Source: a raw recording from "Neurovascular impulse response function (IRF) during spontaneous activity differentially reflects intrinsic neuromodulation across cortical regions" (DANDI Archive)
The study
The authors use widefield imaging of dorsal cortex in awake, head-fixed mice to ask whether the coupling between spontaneous neuronal activity and haemodynamics depends on neuromodulation. Some mice were recorded before and after noradrenergic receptor blockade.

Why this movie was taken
It is one of many recordings, a baseline before blocker injection, with no stimulus; the excerpt was not chosen for its content. The male Thy1-jRGECO1a mouse has an implanted cannula and a window over one hemisphere (anterior stated as up, but the picture may be rotated or mirrored). Left: population neuronal calcium (jRGECO1a), -5.8 to +16.2% dF/F. Right, same field: total haemoglobin from reflectance, -2.0 to +3.4 uM; dilating vessels brighten. Metadata list GRAB_NE, but no norepinephrine panel is shown. Grey is change from each pixel's clip median, so constant differences are removed. Single cells are not resolved. The 54 s clip has 181 frames, 0.3 s apart; every second haemoglobin frame is interpolated. Calcium was corrected for haemoglobin absorption, but vessel artefacts can remain; motion and bleaching were not corrected here. No spatial scale. Body movement was logged highest at 0-4 s, with whisking also high; pupil (2 s means) was largest at 4-6 s and smallest at 42-44 s.

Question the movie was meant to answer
How do cortical calcium and blood volume vary over space and time during spontaneous activity, and how do they relate to each other and to arousal?

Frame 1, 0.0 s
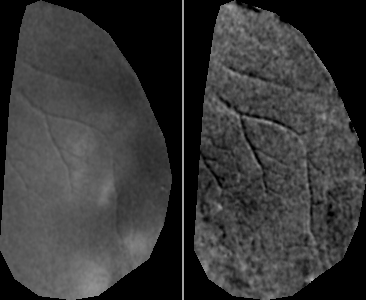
The dorsal cortex of this awake mouse pairs excitatory neurons, whose Thy1-driven jRGECO1a reports pooled spiking and dendritic calcium, with the pial arteries, veins and capillaries that supply them. In other work, active neurons, interneurons and astrocytes relax arteriolar smooth muscle, so blood volume rises after calcium, within about one to two seconds. Noradrenaline from the locus coeruleus, released during arousal, can both excite cortex and constrict vessels, and removing it both weakened and strengthened sensory hyperaemia in mouse barrel cortex (PMC10923894), so it could change that coupling in either direction. This baseline recording asks how the two signals relate before the receptors are blocked.

The animal is moving and whisking, yet its cortex is not globally active. Calcium lies near its clip median over most of the hemisphere, with modest local rises in central patches, probably somatosensory, and in two posterior patches, while lateral cortex is lower. Total haemoglobin is below its median almost everywhere, by about 0.5 uM on average, and is lowest in medial central and posterolateral cortex, so the vascular bed starts relatively empty and shows no dilation yet. The paired dark and light edges along the large vessels, faintly repeated in the calcium map, more likely mean that the brain has shifted with body movement than that these vessels have constricted.

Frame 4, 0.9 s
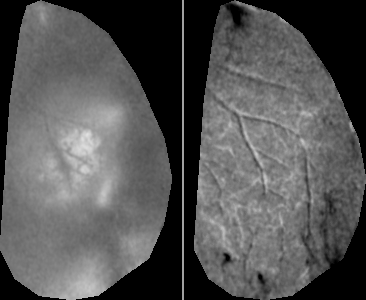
Excitatory neurons in central, probably somatosensory, cortex are being recruited together. Over 0.9 s their pooled calcium rises fastest in a cluster of small rounded patches, by about 8% in the more lateral part; the two posterior patches also strengthen and the surrounding cortex and frontal pole gain less, while lateral cortex stays lowest. Because the mouse is moving and whisking, sensory feedback plus an arousal-related drive is a plausible cause. The patchiness may reflect columnar input, although overlying vessels also divide the signal.

The vascular bed is probably beginning to respond. Haemoglobin rises over most of the hemisphere, most in central tissue, and thin branches in central and posterior cortex now stand out, as expected if small pial arteries are dilating. The rise has almost no lag behind this calcium increase, so activity before the clip or a systemic change may have started it; interpolation also blurs the timing by a fraction of a second. Posterolateral cortex stays well below its median and small spots at the frontal and posterior margins darken, so blood volume does not simply mirror calcium. In other mice, locomotion first lowers haemoglobin in draining and meningeal veins (PMC11931294), a possible cause of such spots. The edges along the large vessels have reversed polarity, supporting brain movement there rather than constriction.

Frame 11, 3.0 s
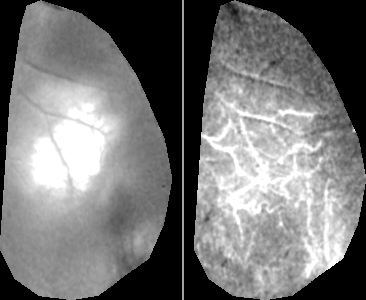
Central, probably somatosensory, neurons fire in two population bursts while the arteries supplying them dilate. Pooled calcium climbs to about 1.8 s, falls back by 2.4 s, then surges to the display ceiling by 3.0 s across two adjoining territories separated by a vessel shadow. The second burst is concentrated here, and the posterior patches and narrow lateral patch weaken from their earlier peak, but almost the whole hemisphere, frontal cortex included, is above its median. Renewed sensory feedback from movement and whisking, on top of a shared arousal drive, is plausible.

The vascular response is smoother along the vessels than in the tissue. A branching, partly tortuous network, probably pial arteries, stands out more and more through 2.4 s, although its total gain and that of the tissue dip slightly at 1.8 s; both then rise sharply to 3.0 s without a dip between the two bursts. This fits smooth muscle relaxing with a lag and integrating earlier activity, so the strongest calcium burst is probably not yet fully expressed in blood volume. Posterolateral cortex switches from below its median at 1.8 s to about 2.9 uM above it at 3.0 s. A local patch there was active through this interval, so delayed local dilation is likely, added to a rise in blood volume across the hemisphere.

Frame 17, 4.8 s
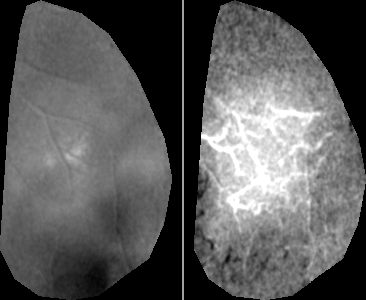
Central, probably somatosensory, neurons end their burst while their vessels keep filling. Pooled calcium stays at the display ceiling through 3.9 s, drops by 4.2 s, holds through 4.5 s, then falls by about half or more by 4.8 s, so synchronous firing is probably stopping as sensory feedback wanes near the end of the strongest logged movement. A posterolateral patch is strongest at 3.6-3.9 s and then fades, while posterior cortex falls below its median.

Haemoglobin dips across the hemisphere at 3.6 s, then climbs again in central arteries and in the tissue between them to a maximum at 4.8 s, so the local dilation outlasts the brief shared dip and is still high as calcium collapses. This is consistent with dilation reaching arterioles and capillaries with a subsecond lag. Posterior haemoglobin returns to about its median by 3.6 s, before the calcium drop there, and the posterolateral gain of 3.0 s is also lost within 0.6 s. Because frontal and lateral cortex give back blood volume at the same moment, a systemic change or redistribution is likely, with brain movement adding to the vessel edges. The pupil is near its largest at 4-6 s, so noradrenergic constriction is possible, but norepinephrine is not shown.

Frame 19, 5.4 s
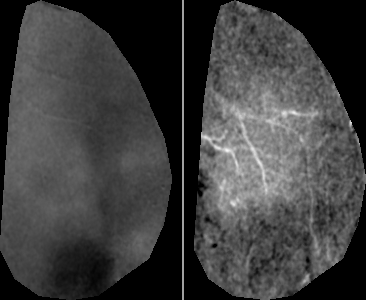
The central vessels now give back much of the blood volume they gained, within about 0.6 s of calcium's final collapse between 4.5 and 4.8 s. The last central calcium patches are gone by 5.1 s and most of the hemisphere is quiet; a lateral rise also fades after 5.1 s. Haemoglobin in the tree and nearby tissue drops by about two thirds within 0.6 s, and the tortuous fine branches largely merge into tissue that is itself darkening. Several larger trunks stay raised, perhaps because bigger arteries recover more slowly, or because some are draining veins.

Loss of neuronal vasodilator drive, letting smooth muscle regain tone, probably explains much of this. The fall is fast, though, and haemoglobin also declines outside the formerly active territory, so noradrenergic constriction near peak pupil size or a systemic flow change may contribute. Probably visual posterior cortex remains the calcium low point, and haemoglobin there stays below its median. Its blood volume fell before its calcium did, so the later silence can help keep it low but cannot have started the decline.

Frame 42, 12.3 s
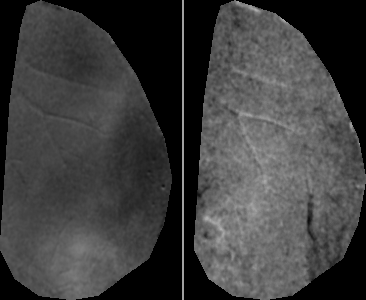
Central, probably somatosensory, cortex goes through a second full activation and dilation cycle. A brief central rebound of calcium at 5.7 s, shared by the hemisphere, pauses the loss of blood volume but refills nothing visibly. The vessels then lose their remaining extra blood, and by 7.8 s haemoglobin is about 0.8 uM below its median across the hemisphere. That breadth suggests a systemic or noradrenergic component, although norepinephrine is not shown. Central neurons begin to fire at 7.8 s and burst at 8.1 s, most strongly in the more medial cluster, then fade by 8.7 s. Haemoglobin turns upward within about 0.6 s, and at 9.0 s the branching arterial tree over that territory reaches the display ceiling and nearby tissue fills too. A rise and a peak that both trail calcium by less than a second fit neurovascular coupling.

The dilation largely collapses by 9.9 s, and some of its branches fall below their median by 11.1 s, as if smooth muscle tone had overshot. Activity meanwhile appears in frontal-lateral and posterolateral patches without local filling; posterolateral blood volume even falls. Weak central firing at 11.4 s is followed by a small, widespread gain in haemoglobin at 12.0 s. By 12.3 s, probably visual posterior neurons are active while haemoglobin there is near its median.

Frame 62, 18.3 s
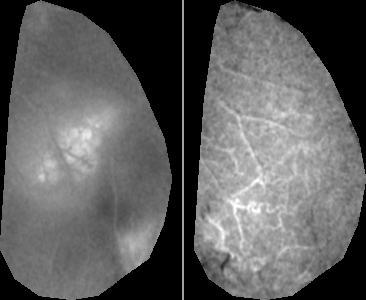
Cortex moves from scattered, local firing into a broad, probably movement-linked activation with two central bursts; body movement is logged high again at 16-20 s. Until 16.2 s, neurons fire in brief patches that shift among posterior, lateral and frontal-lateral cortex. Haemoglobin falls widely to a low at 13.8 s, with little change in calcium, then rebounds by 14.4 s after only a weak central and posterolateral rise, so these swings look more systemic than locally driven. The posterior activity of 12.3 s has no clear later filling.

By 17.4 s calcium has risen across most of the hemisphere. Central, probably somatosensory, neurons burst at 17.7 s, pause at 18.0 s and burst again at 18.3 s in two clusters of rounded patches. Paired vessel edges at 16.2 and 17.4 s suggest the brain is moving. By 18.0 s blood volume has jumped across the hemisphere and the arterial tree, including the tortuous branch, has filled, about 0.6 s after the broad rise and 0.3 s after the first burst; at 18.3 s the central tree is still raised. It extends posterior to the clusters, perhaps through dilation conducted along endothelium or broader drive. Posterolateral vessels fill at 18.0 s with the rest but are already emptying at 18.3 s although their neurons remain active, so a shared, probably systemic, component is riding on the local one.

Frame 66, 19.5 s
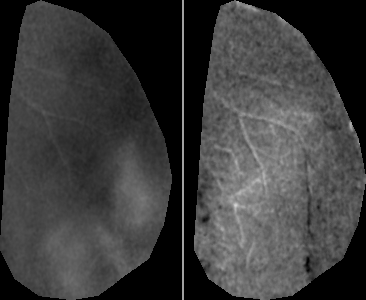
Central, probably somatosensory, neurons finish their burst abruptly, and firing moves to lateral and then posterior cortex. Pooled calcium peaks at 18.6 s, when frontal-lateral cortex joins in, then loses its bright cluster within 0.3 s. Such a fast collapse suggests that synchronous firing stopped, perhaps through inhibition or the loss of a movement-linked drive. A lateral zone is active by 18.9 s and posterior, probably visual, cortex by 19.5 s. This could be spread between areas or separate inputs.

The arterial tree is fullest near 18.6 s, then its tortuous branch fades while central tissue stays modestly filled through 19.2 s. Blood reaching arterioles and capillaries could explain this. The tree peaks together with the 18.6 s burst, so it is probably following the broad rise and first burst at 17.4-17.7 s, with the later firing only sustaining it until about 19.2 s. Posterolateral cortex shared the early filling, but its vessels are back near their median by 18.6 s and slightly below it by 19.5 s despite strong local firing at 18.3-18.6 s, so blood volume there follows the shared change more than the local neurons. The darkening lateral vessel may be a vein losing blood or brain movement.

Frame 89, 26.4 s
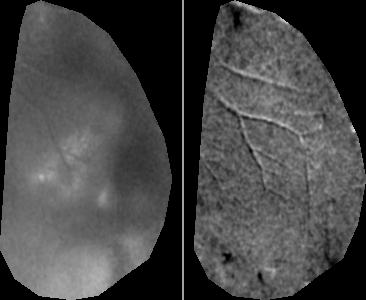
Neurons move from scattered local firing into a third broad activation, and their vessels have not yet answered. A lateral group fires strongly but briefly at 20.4 s, with blood volume there still below its median for about a second afterwards. Posterior and posterolateral neurons then fall quiet at 21.6 s, and calcium patches shift among frontal, lateral and posterolateral cortex until 25.2 s. From 26.1 s calcium is raised across much of the hemisphere, and by 26.4 s it is strongest in posterior, probably visual, cortex and the familiar central patches, while lateral cortex stays low. Strong paired vessel edges suggest brain movement, and logged movement and whisking are high at 26-28 s after a still period at 24-26 s, making a movement- or arousal-linked drive plausible. Haemoglobin near its median is expected if this activation has only just begun.

Before that, haemoglobin swings widely: at 20.7 s the posterior branches of the filled tree fall far below their median, most vessels refill by 22.2-22.8 s, and blood volume drops again at 24.0-24.6 s. No calcium swing of matching size appears, so vasomotion or systemic flow probably contributes; noradrenergic constriction is untested. Posterolateral cortex is among the lowest at 24.0 s, when its neurons are also quiet, so that low says little about coupling. The lateral vessel's dark line changes to paired edges, fades near 24.0 s and returns by 24.6 s, which favours movement over steady venous emptying.

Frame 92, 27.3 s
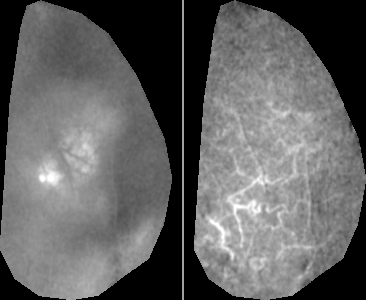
Arteries over central and posteromedial cortex now answer the broad activation that began at 26.1-26.4 s, while central, probably somatosensory, neurons start a second burst. Pooled calcium dips across central and posterior cortex at 26.7 s. It then recovers in the more lateral central cluster and a posterolateral patch by 27.0 s, and both central clusters burst by 27.3 s, most strongly in two small medial spots. Such separate spots probably mean that local neuronal groups are recruited one after another, perhaps by renewed sensory feedback.

The arterial tree is already filled at 27.0 s, so the 27.3 s peak cannot have caused its dilation; earlier drive, or systemic flow, must have. Interpolation blurs the onset and probably mixes slightly later filling into 27.3 s. The brightest posteromedial branches lie away from the burst, consistent with preceding posterior activity or conducted dilation. Posterolateral vessels start from a lower level but gain about 1 uM between 26.4 and 27.0 s, nearly as much as central cortex, so after this shared activation they respond too. Frontal cortex stays nearest its median in calcium.

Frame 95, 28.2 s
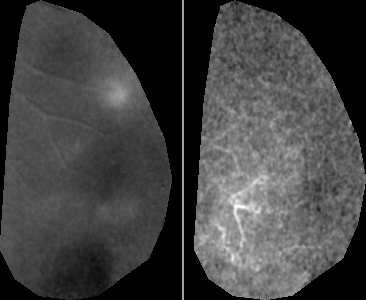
Central, probably somatosensory, neurons end their burst within 0.6 s, and cortical activity drops broadly. The two medial spots fade first, by 27.6 s, and only a faint trace of the more lateral cluster remains at 27.9 s. Posterolateral neurons hold through 27.6 s and then fall quiet, while a frontal-lateral group emerges at 27.9 s and sharpens by 28.2 s. Posterior, probably visual, cortex falls well below its median, perhaps because excitatory input is withdrawn or inhibition follows its earlier activity.

Arteries fill most at 27.6 s. Most of that gain was present by 27.0 s and so belongs to the activation of 26.1-26.4 s; the burst at 27.0-27.3 s may have added the last part, if the lag is only a few tenths of a second. By 28.2 s most branches and lateral tissue have lost haemoglobin, leaving mainly the posteromedial tree filled. Smooth muscle has therefore probably regained tone over most of the territory; systemic or noradrenergic constriction could also contribute. The frontal-lateral group has no matching filling yet, but it is too recent to judge its coupling.

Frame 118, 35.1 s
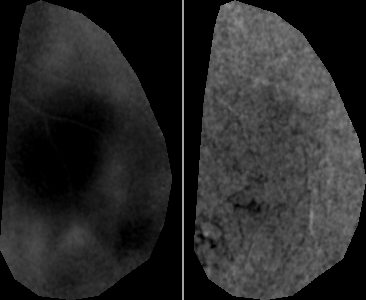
Central, probably somatosensory, neurons fall into their deepest synchronous quiet so far, after several seconds of scattered firing. Pooled calcium is low by 28.8-29.4 s, then patches appear in central and posterolateral, lateral, frontal-lateral and again lateral and posterior cortex. Central firing weakens at 34.8 s and by 35.1 s a broad, rounded central territory reaches the display floor; posterior and lateral cortex is lowered about half as far, and frontal cortex stays near its median. Lost thalamic input, or a down-state-like pause, could explain this. The pupil is at its recording median, so a large arousal drop is not evident.

Blood volume follows only partly. By 28.8-29.4 s it has dropped widely and the posteromedial arteries undershoot, probably as smooth muscle overshoots its resting tone. The frontal-lateral group of 28.2 s therefore produced no visible filling. Most of the hemisphere then refills at 31.2 s after only weak firing, which suggests systemic flow. The stronger frontal-lateral burst at 32.4-32.7 s is followed by filling there at 33.6 s, about twice the hemisphere average, so a local response probably rides on a shared one. Posteromedial vessels are already lower by 34.8 s, so the central silence cannot fully explain the emptier branches at 35.1 s.

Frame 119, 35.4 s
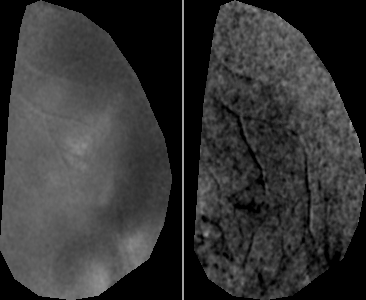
Central, probably somatosensory, neurons switch from deep quiet to broad firing within 0.3 s. Pooled calcium climbs from the display floor to above its median across the silent territory, with a small focus of strongest recruitment, and posterolateral cortex reverses from low to high. Such a fast, shared rebound supports a down-state-like pause ending, perhaps through renewed thalamic or arousal drive. Lateral cortex recovers only part of the way and frontal cortex, which had not been silent, barely changes, so the drive is not uniform. Vessels look pale against silent tissue but dark against active tissue, as expected if the swing comes from neurons.

Blood volume is now low: a large central vessel, the lateral vessel and posterior branches have lost haemoglobin, as has much surrounding tissue, to one of the deepest hemisphere-wide lows so far. Because alternate haemoglobin frames are interpolated, this loss happened somewhere in the last 0.6 s. The new firing is too recent for dilation, so the loss probably reflects the quiet of 34.8-35.1 s, or systemic or noradrenergic constriction. The sharp vessel darkening is fast enough that brain movement probably contributes, especially along the lateral vessel's paired edge.

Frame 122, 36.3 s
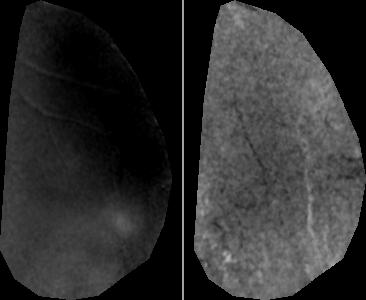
Cortical neurons cannot sustain the rebound seen at 35.4 s. Pooled calcium returns to about its median across central cortex by 35.7 s and lies below it over most of the hemisphere by 36.0 s. By 36.3 s frontal and lateral cortex reaches the display floor. This silence has a different centre from the one at 35.1 s, so pauses probably alternate between territories, perhaps as thalamic or arousal drive fluctuates; the earlier pause ended only briefly. Posterolateral neurons are the exception: their marginal patch fades, and a separate group farther forward appears by 36.0 s and becomes a compact focus.

Blood volume rebounds to near or slightly above its median by 36.0 s, about 0.6 s after the brief firing. The gain is largest in posterolateral and posterior cortex, which took part in that firing, about 1 uM in central cortex, and smallest in lateral cortex, which fired least. That pattern partly fits local coupling. Frontal-lateral cortex gains as much as central cortex without comparable firing, however, so systemic refilling probably contributes. The sharp vessel darkening mostly clears within 0.6 s, which makes brain movement a likely part of the vessel signal at 35.4 s. Any loss caused by the new silence may still be lagging.

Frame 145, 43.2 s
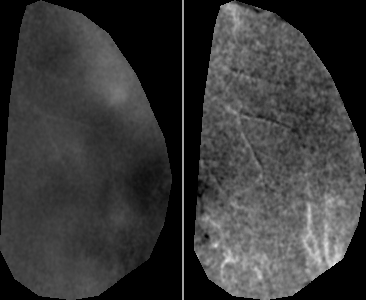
Cortical neurons leave a second dip of silence and return to local firing that hops between territories, interrupted by broad pauses. Lateral and posterolateral cortex reaches the display floor again at 36.9 s. Pooled calcium recovers by 37.5 s, falls broadly at 38.4 s, and a lateral patch is active by 38.7 s; frontal-lateral neurons take over at 39.6 s. Much of the hemisphere is quieter at 40.8 s, then central and posterolateral groups fire at 42.0 s and the frontal-lateral group again by 43.2 s. The pupil is now at its smallest for the clip, but only a little under the recording median, and body movement is logged well above its median, so this patchwork need not mean low arousal.

Blood volume falls strongly in central and lateral cortex at 37.2 s, soon after the silence, then recovers. An equally deep, wide drop at 40.8 s coincides with the calcium pause, suggesting a shared or systemic influence. After the central and posterolateral firing of 42.0 s, haemoglobin rises across the hemisphere at 42.6 s, a 0.6 s lag that fits coupling, and central cortex empties again by 43.2 s. Posterolateral branches remain filled then, but they have been raised for most of the time since 37.8 s even while local calcium was low, so a slow vascular change there adds to any local response. Central vessels show paired edges from probable brain movement.

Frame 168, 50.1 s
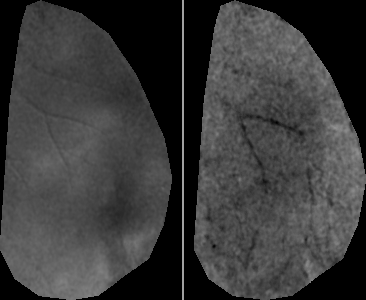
Cortical neurons keep alternating between local firing and pauses while the pupil widens back to about its recording median. A modest, widespread rise at 43.8 s shrinks to small central-lateral and posterolateral groups by 44.4 s. A rounded posterior, probably visual, territory is silent from 44.7 to 45.6 s, when strong lateral firing appears with weaker frontal activity. Calcium drops by 47.1 s, rises widely at 47.4-47.7 s with a posterolateral focus, then falls most in frontal and lateral cortex at 48.9 s and more broadly at 49.5 s. At 49.8 s posterior and central neurons fire again, and they remain active at 50.1 s.

Blood volume follows in part. By 46.2 s, 0.6 s after the lateral firing, lateral vessels and tissue gain nearly 1 uM while the posterior territory stays low, a match to the calcium pattern. Frontal-lateral and medial filling is too broad for that alone. Haemoglobin then falls widely at 47.4 s, after the calcium drop, and the posterolateral focus has only weak later filling, so systemic swings probably mix with local coupling. The large central vessel looks haemoglobin-poor in most of these frames, possibly from lasting constriction or drainage, although brain movement may contribute. The posterior firing is too recent to judge.

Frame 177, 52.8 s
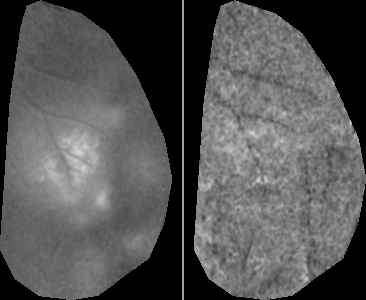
Central, probably somatosensory, neurons burst out of a broad pause, and their vessels begin to refill. After brief lateral firing at 50.4 s, pooled calcium falls until lateral and posterior territories are well below their median at 51.6 s. One central cluster ignites by 51.9 s, within 0.3 s; activity spreads across the central territory, a posterior patch and a small lateral focus join by 52.2 s, and firing is strongest at 52.8 s. This resembles the rebound at 35.4 s but is sustained, perhaps by renewed thalamic or arousal drive.

Posterior and posterolateral vessels fill by 50.4 s, about 0.6 s after firing there, and peak near 51.0 s; their gain of more than 1.5 uM in posterolateral cortex shows that vessels there can follow local neurons. Central vessels instead empty until 51.6 s, and medial ones until 52.2 s, despite the burst, as expected if they still reflect earlier quiet; noradrenergic or systemic constriction remains possible. By 52.8 s central tissue refills, about 0.9 s after ignition, fitting a subsecond lag. Much of the hemisphere also rebounds, so systemic flow or brain movement probably contributes.

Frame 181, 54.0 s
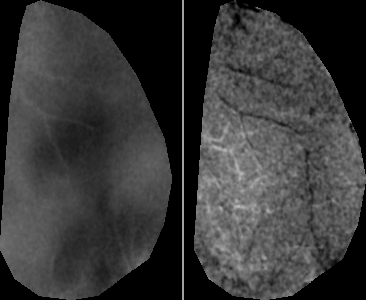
Central, probably somatosensory, neurons end their burst within 0.3 s, just before the arteries over that territory dilate most. Pooled calcium falls close to its median by 53.1 s and below it by 53.4 s, while lateral and frontal-lateral neurons become active. After a brief partial recovery at 53.7 s, part of the central territory and parts of posterior cortex are quiet again by 54.0 s, less deeply than in the earlier central silence. Inhibition or lost thalamic drive could explain so fast a stop.

The branching arterial tree fills between 52.8 and 53.4 s, about 1.5 s after the burst ignited but only about 0.6 s after firing was strongest, then fades by 54.0 s, roughly a second after firing stopped. This delayed rise and fall supports neurovascular coupling, and it suggests that the subsecond refilling at 52.8 s was only the onset of the response. The tree's reach posterior and medial to the burst suggests conducted dilation or broader drive. Frontal cortex and the large lateral vessel lose haemoglobin by 54.0 s, perhaps through systemic flow or brain movement; noradrenaline's role remains untested in this baseline.

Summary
Excitatory cortical neurons fire in pooled bursts. Arteries over the active territory then probably dilate as local signals relax smooth muscle, while systemic flow and neuromodulators can add to or oppose this. Central, probably somatosensory, neurons burst most strongly at 3.0-3.9 s, during the highest logged movement, and again at 8.1, 17.7-18.6, 27.3 and 51.9-52.8 s. Weaker firing hops among lateral, posterior and frontal territories. Synchronous quiet occupies posterior cortex at 5.4 and 45.0 s, central cortex at 35.1 s and frontal-lateral cortex at 36.3 s, with a shallower central dip at 54.0 s.

Arterial trees fill after broad or central activity, at 3.0-4.8, 8.4-9.0, 18.0-18.6, 27.0-27.6 and about 53.4 s, then empty within a second or two. Central blood volume follows central calcium best at a lag near 0.6 s. Blood volume also falls widely without a matching calcium change, notably at 13.8 and 24.0 s, so vasomotion, systemic flow or noradrenergic constriction probably contributes. In mouse visual cortex, a comparable global component of haemodynamics follows pupil size rather than the stimulus (PMC4922613). Brain movement complicates the large-vessel signals.

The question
The movie answers partly. Calcium varies as areal patches and pauses that can switch within 0.3 s; blood volume varies more slowly, along vessels and across the hemisphere. Coupling is clearest in central cortex (correlation about 0.8 at 0.6 s), moderate in posterior cortex (about 0.6) and weak in lateral and posterolateral cortex (0.3-0.4). It is inconsistent outside the centre: the posterior firing of 12.3 s and the frontal-lateral group of 28.2 s had no clear filling, while frontal-lateral firing at 32.4 s and lateral firing at 45.6 s were followed by local filling. Movement and firing rise together at 2-4, 16-20 and 26-28 s, but the 8.1 s burst came with little logged movement, and similar movement near 42-44 s brought only weak central firing. Pupil size is coarse and stays near its recording median, so this clip samples little of the arousal range. Norepinephrine is not shown, so neuromodulatory dependence is untested here. In one clip from the same mouse after receptor blockade the best central lag was about 3.6 s, against 0.6 s in both baseline clips, but its pupil was far smaller, so drug and arousal state cannot be separated.

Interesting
1. Central bursts return to two clusters of rounded patches, sharpened to paired spots at 27.3 s. These could be body-part or barrel representations. I am confident of the recurrence, unsure of its cause, since vessels also divide the signal. Map somatosensory responses in the same mouse and align them with limb and whisker video.

2. Silence has areal shape and moves between territories (5.4, 35.1, 36.3, 45.0 s), sometimes ending in a sharp rebound. It could be local down-states or inhibition. I am fairly confident of the pauses, less of the mechanism. Record laminar potentials with inhibitory-neuron calcium.

3. Vessel classes appear to diverge. Straight trunks stay filled at 5.4 s, the tortuous tree dominates at 27.0-27.6 s beyond the active clusters, and posterolateral vessels are mostly haemoglobin-poor before about 25 s but often raised after 33 s whatever the local calcium. This could mean conducted arterial dilation, slower venous drainage and slow regional vasomotion; I am moderately unsure because of movement. Register the images, identify arteries and veins, and measure diameters with two-photon imaging.

